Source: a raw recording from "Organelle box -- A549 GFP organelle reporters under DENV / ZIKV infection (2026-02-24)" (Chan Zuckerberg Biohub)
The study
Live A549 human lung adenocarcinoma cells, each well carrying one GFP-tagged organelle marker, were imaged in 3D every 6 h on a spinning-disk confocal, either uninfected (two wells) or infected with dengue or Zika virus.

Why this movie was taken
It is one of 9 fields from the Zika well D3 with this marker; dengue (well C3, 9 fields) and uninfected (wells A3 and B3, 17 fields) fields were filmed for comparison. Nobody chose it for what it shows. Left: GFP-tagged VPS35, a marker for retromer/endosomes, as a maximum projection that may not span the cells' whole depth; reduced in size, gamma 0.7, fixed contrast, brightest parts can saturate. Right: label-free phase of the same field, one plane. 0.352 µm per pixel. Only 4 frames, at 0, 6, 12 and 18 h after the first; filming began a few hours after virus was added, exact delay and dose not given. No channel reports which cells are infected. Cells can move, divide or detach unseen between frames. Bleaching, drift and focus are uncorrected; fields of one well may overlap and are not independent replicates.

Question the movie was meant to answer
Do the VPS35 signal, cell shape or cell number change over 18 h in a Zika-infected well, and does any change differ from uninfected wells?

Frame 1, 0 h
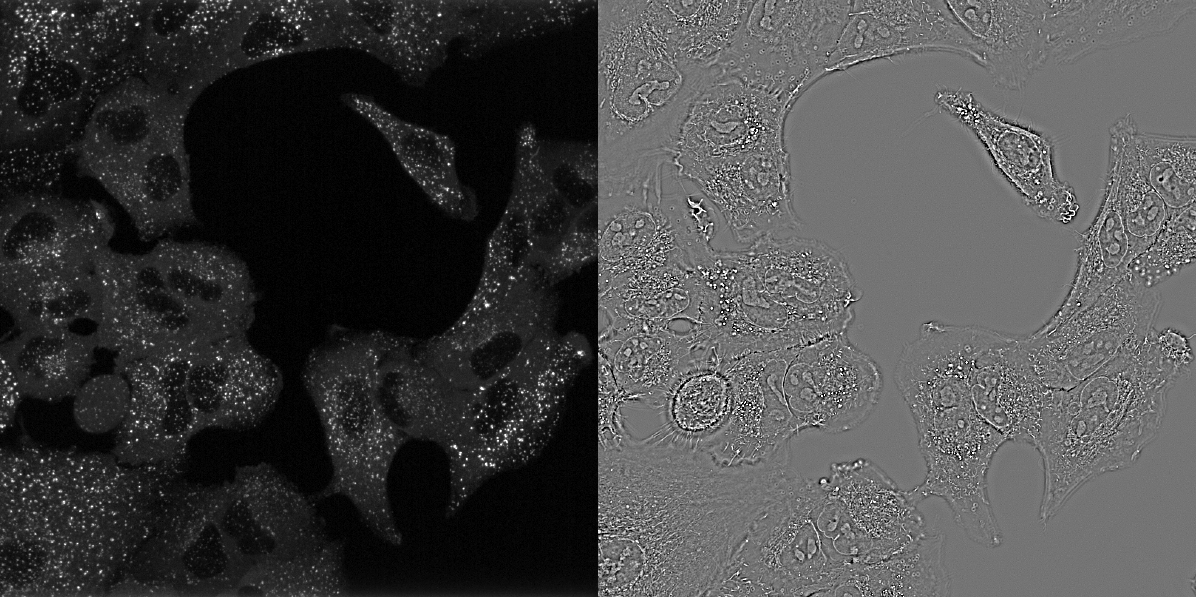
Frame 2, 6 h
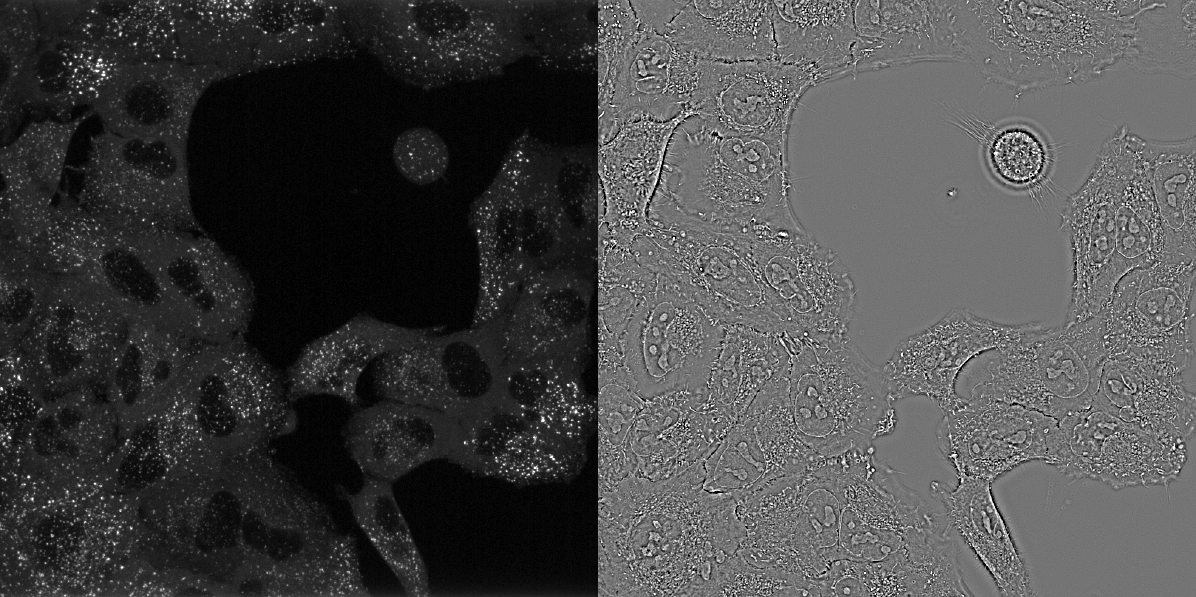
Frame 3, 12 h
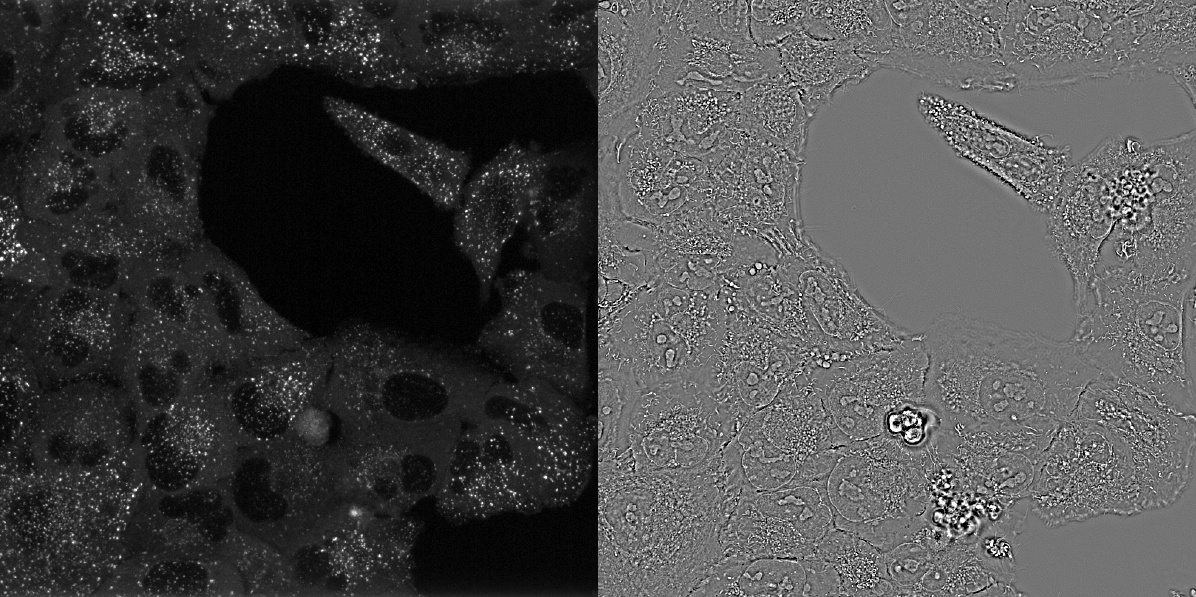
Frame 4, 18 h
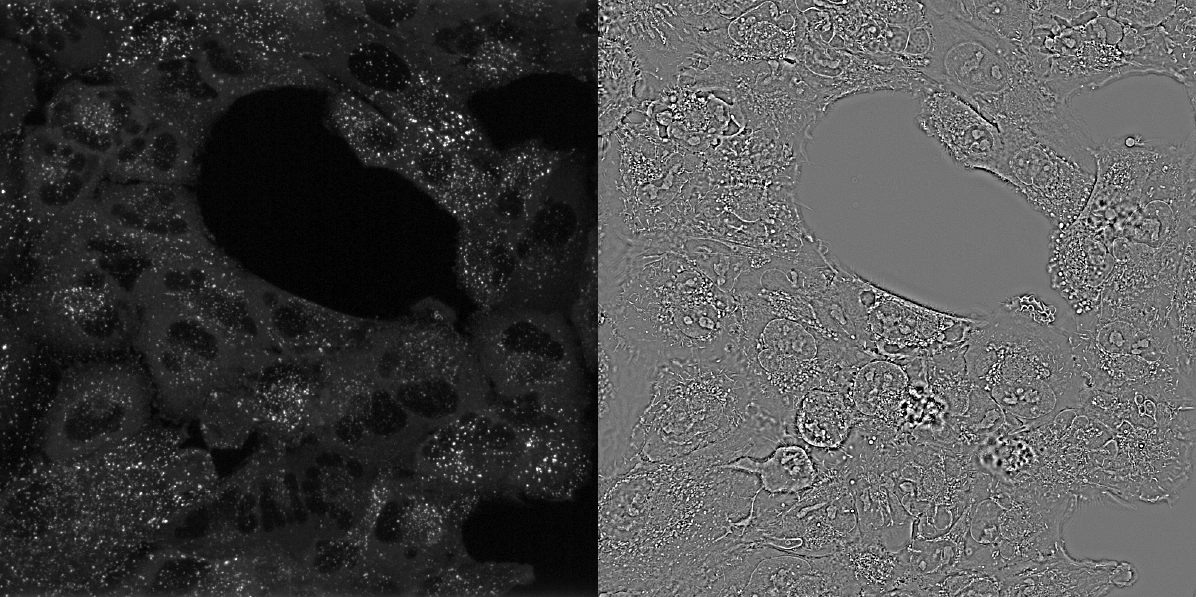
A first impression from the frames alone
Possible stepwise wrapping of a nucleus round one endosome-rich core, from crescent to ring to multiple lobes. Seen: at 0 h one dim cell has a crescent nucleus with puncta in its hollow. At 6 h a dim cell just below has dark patches on either side of a punctate core. At 12 h a similar core lies among voids lower down, and at 18 h a core is ringed by many small voids. Inference: these could be successive states of one cell or its progeny, with the core growing and the nucleus deforming. Zika compartments at the centrosome are known to deform nuclei. Filming began hours after virus addition, so an early infected cell is possible at 0 h. Identity across 6 h gaps is uncertain.

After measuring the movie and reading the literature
Dented and many-lobed nuclei around endosome clusters
In the Zika well some cells have a dented nucleus hugging an endosome cluster, and by 18 hours a few show many small nucleus-like spaces around such a cluster, but uninfected cells show dents and milder lobing too, and no cell could be followed through these shapes in order.

The first reader proposed that one cell wraps its nucleus round an endosome cluster, from crescent to ring to many lobes. Testing that needs tracking, a DNA label and an infection label, none of which these files contain. Core size was not measured. The sequence is therefore untested, and none of its 3 links could be made.

Of the 4 named shapes, 2 are clear. At 0 h a dim cell has a crescent-shaped GFP-free area holding fine VPS35 puncta in its hollow, and phase places a nucleus there. At 18 h a core is ringed by about 6-9 small voids, several with their own outline. At 6 h the two dark patches look in phase like the ends of one elongated nucleus with puncta projected across it, so the maximum projection could have made that 'ring'. At 12 h the cell has a smooth round void and a smaller one, less deformed than at 0 h.

At 6 h the crescent cell could equally be a neighbour with a smooth oval nucleus, which would be a reversion. A second 18 h ring lies far from the named group.

By eye, dented nuclei beside endosome clusters occur in both uninfected fields. In one they are about as concave as the Zika crescent (0.77 and 0.83 against 0.74; a check, some clipped); a sampled nucleus in the other was not (0.91). In this dataset a dent alone does not mark infection.

Clear rosettes appear in 3 of 3 Zika fields from one well, lobed clusters in 1 of 1 dengue field, and only milder forms in 2 of 2 uninfected fields, scored by eye and not blind. Small round voids per large void at 18 h were 2.9-3.8 in infected and 1.8-1.9 in uninfected fields, and concave large voids also leaned towards infected fields. Against this, Zika fields were already 2.4-3.3 at 0 h against 1.8-2.6 uninfected, one Zika field fell with time, cluster counts did not clearly differ, and the detector missed a visible rosette while accepting texture. Virus as the cause is untested.

The archive has no paper. The nearest paper opened, PMC8699624, reports bean-shaped nuclei against the Zika viroplasm. PMC13288479 shows one-sided replication clusters in A549, and PMC5180086 micronuclei in Zika-infected progenitors. What remains possibly new is the rosette around an endosome cluster; a limited search found no description.

Conclusion (inference): dented nuclei also found in controls, projection overlay, and a few multi-lobed or micronucleated cells that may be commoner in infected wells.

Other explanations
The weights are not exclusive.
1. Projection overlay (0.35 as a major contributor at 6 h, low elsewhere): puncta above or below an oval nucleus cut it into apparent patches. For: one elongated phase outline at 6 h. Against: at 0 h, in the 12 h bean cell and at 18 h, phase boundaries follow the GFP voids. No z-stack was available to test it.
2. Virus compartment denting the nucleus (0.35 for some late cells): bean nuclei beside the Zika viroplasm are published. For: weak excess of lobed or concave voids in infected fields. Against: dents in uninfected cells; no virus or ER label; endosomes are not the viral compartment.
3. Micronuclei after faulty mitosis gathered round a centre (0.4 for the true rosettes): small voids have separate phase outlines; such mitoses are published for Zika in neural progenitors. Against: no mitosis seen to lead to one; no DNA channel.
4. Vacuoles (0.15 for the smallest voids): against, several contain nucleolus-like phase detail.
5. One cell wrapping stepwise (0.06): not excluded by the 6 h gaps, but 0 of 3 links could be made.

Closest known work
Nearest opened: PMC8699624 (passages read). Zika viroplasm beside the nucleus, toroidal in 60% of infected cells at 24 h, nucleus 'typically distorted into a concave bean-like shape'; DENV-2 forms similar viroplasms. Same: concave nucleus around a centrosome-associated compartment. Differs: fixed cells (SNB19 in the figure legend read) with ER and viral stains; VPS35 and multi-lobed rosettes did not appear in the passages read. What is left as possibly new is only the rosette of many small voids round an endosome cluster in A549, with no proof that virus causes it.
PMC13288479 (opened): WNV and Zika replication vesicles cluster on one side of the nucleus at the MTOC in A549 with a vimentin cage; nuclear lobing not in the passages read.
PMC10754076 (opened): live imaging of Zika ER compartments converging near the nucleus; ER, not endosomes.
PMC5180086 (opened): supernumerary centrosomes, abnormal mitosis and micronuclei in Zika-infected neural progenitors; not rosettes.
PMC13517270 (opened, keyword search returned nothing). PMC516025 (not opened, abstract only): cytoskeleton and lobed nuclei in uninfected HL-60 cells.

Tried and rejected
Automatic voids: include cell gaps and edges; cluster counts gave no clear group difference, while the share of concave large voids leaned towards infected fields; neither is relied on. Stricter round-lobe detector: groups of 5 or more at 18 h were 9, 4, 6 (Zika), 5 (dengue), 3, 2 (uninfected), but many hits shown were texture or edges, the main field was already high at 0 h, ZIKV_7 fell, and a visible rosette was missed. Shuffled, rotated fields: recognisable and the key was never opened, so not blind; fields matched to conditions by layout; by eye about 2-4 many-void cells per infected 18 h field, 0-2 per uninfected 18 h field, 0-1 per 0 h field; the ranges touch at 2. Per-cell contours are often clipped at crop edges. Core diameter was not measured. Searches for multi-lobed nuclei in flavivirus infection found no direct description; titles and abstracts only.

